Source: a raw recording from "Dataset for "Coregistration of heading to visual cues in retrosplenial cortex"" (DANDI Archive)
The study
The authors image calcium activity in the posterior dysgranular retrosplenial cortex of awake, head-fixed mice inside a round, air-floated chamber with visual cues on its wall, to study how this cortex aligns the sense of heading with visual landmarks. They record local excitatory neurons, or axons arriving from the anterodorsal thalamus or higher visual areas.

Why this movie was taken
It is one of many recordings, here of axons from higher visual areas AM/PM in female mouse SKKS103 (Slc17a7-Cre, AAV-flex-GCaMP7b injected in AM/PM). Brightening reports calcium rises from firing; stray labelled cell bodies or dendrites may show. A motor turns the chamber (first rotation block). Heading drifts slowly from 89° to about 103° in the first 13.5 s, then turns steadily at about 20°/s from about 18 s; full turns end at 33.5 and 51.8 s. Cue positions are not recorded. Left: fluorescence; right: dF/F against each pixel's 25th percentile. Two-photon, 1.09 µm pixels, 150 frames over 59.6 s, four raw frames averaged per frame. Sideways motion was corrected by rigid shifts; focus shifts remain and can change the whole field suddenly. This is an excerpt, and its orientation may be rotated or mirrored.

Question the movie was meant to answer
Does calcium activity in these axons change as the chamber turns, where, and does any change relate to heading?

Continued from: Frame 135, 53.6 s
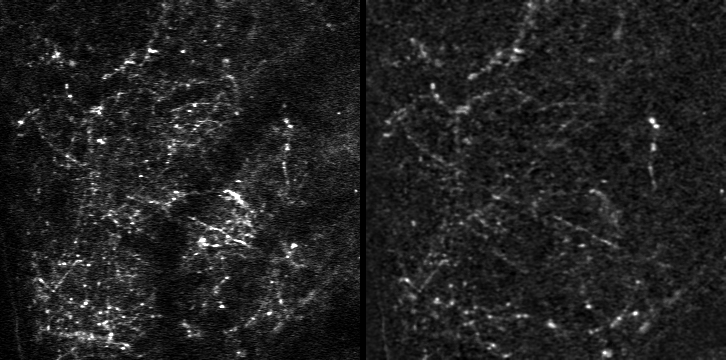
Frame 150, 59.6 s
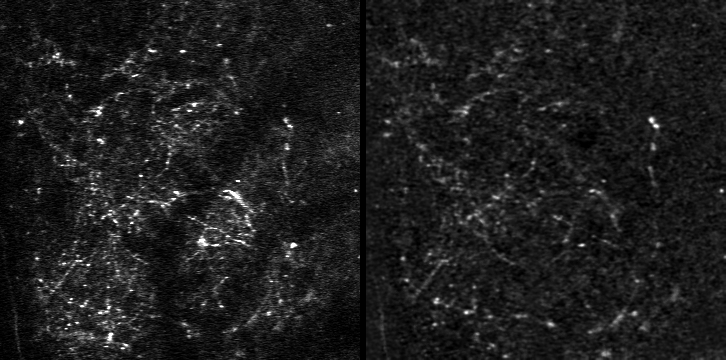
The axons recruited around 47–49 s now fade at different rates, while one right-hand axon stays bright. Some lower-left boutons return nearly to baseline by 59.6 s, whereas several left-hand and upper processes keep most of their rise. Neighbours parting company in a sharp, steady field fits calcium clearing from separate axons better than one focus change, though slow tilt could contribute.

The right-hand axon's paired varicosities remain raised to 59.6 s, and its beads weaken by about a fifth after 46 s. Its elevation has now lasted about 20 s, more than a full turn, at headings where the same spots were dark on the first turn, which argues against heading tuning. Sustained firing is possible, but so is a lasting local change in plane, and the varicosities lie at the display ceiling, so their spiking pattern cannot be read.

An upper strand fades by 55.6 s, while a neighbouring arch weakens, then recovers by 57.6 s. The dense patch's oblique axon breaks into fragments by 59.6 s. A central process appears in pieces at 55.6 and 56.8 s, forms a longer line at 58.4 s and is largely lost by 59.6 s. Brief calcium entry is plausible, but piecemeal appearance also fits tilt.

Overall, some axons are probably active during turning, but no convincing heading-locked response emerges.

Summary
Excitatory neurons in visual areas AM and PM send axons into retrosplenial cortex, where visual information can help anchor the sense of heading. Spikes admit calcium at their varicosities, and GCaMP7b brightens, then fades over about a second or more. Resting fluorescence shows many boutons without requiring them to fire.

Before steady turning, an upper strand was repeatedly raised (0–17.6 s), then lost about half its contrast at 18.0 s as the plane changed. The cortex moved often, notably at 7.6–9.2, 13.6, 16.4, 20.8 and 29.6 s. Much of this was sideways: about 5–7 µm at 7.6 s, 35 µm at 8.4 s and 5 µm at 20.8 s. Changes of depth probably added to it. Axons vanished and returned together within 0.4 s or so, which fits displacement better than shared silencing and firing.

During the first turn, an oblique axon in the dense patch was raised at about 25.6–28.0 s, and probably again from 30.8 s. The tissue then became steady. A right-hand axon brightened between 39.2 and 39.6 s, and its paired varicosities stayed bright to 59.6 s. From 46.8 to 48.8 s many left-hand and lower-left axons brightened together, then faded at different rates.

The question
In part: activity probably changed locally during turning, but nothing supports heading tuning. The two best cases are the right-hand axon (39.6–59.6 s), whose varicosities and beads rose together beside sharp, stationary neighbours, and the left-hand and lower-left group (from 46.8 s), where brightening spots outnumbered dimming ones about five to one without sideways movement or blur. The axon outlasted a full turn and was dark at matching first-turn headings. The group rose near 0° heading; its first pass there was blurred, but it was at baseline by 31.6 s, although its later rise lasted many seconds. Neither pattern fits narrow heading tuning. The dense-patch axon showed no distinct increase when its heading returned at 44–46 s, and the 19–20 s candidates did not recur. The frames at 8.4, 14.0, 20.8 and 30.0 s show how displacement mimics responses. With little more than two turns and repeated displacement, weak or broad tuning cannot be excluded.

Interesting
1. The right-hand axon switched within about 0.4 s to a bright state lasting about 20 s. This could be sustained firing driven by arousal or motion, slow calcium clearance, or a local plane change; its varicosities reach the display ceiling, hiding their pattern. Confidence in firing is moderate. Volumetric imaging with a calcium-insensitive second label, plus pupil and running measurements and rotation in darkness, would separate these.

2. Many axons brightened together over about 2 s near 47–49 s. A shared drive such as arousal or movement could recruit them, or a small depth change could reveal them: axial shifts of a few micrometres alter bouton brightness in awake mice (PMC7318612). Confidence in firing is moderate. Depth-corrected imaging with face and body video over many turns would test it.

3. Large brain displacements clustered before and early in rotation and were not seen after about 31 s. Residual sideways offsets of this size are absent from two other recordings checked, one from the same mouse. The mouse may brace and then settle, or the motor may shake the chamber. Confidence is high in the pattern and low in its cause. Body video, chamber accelerometry and repeated rotation blocks would test it.

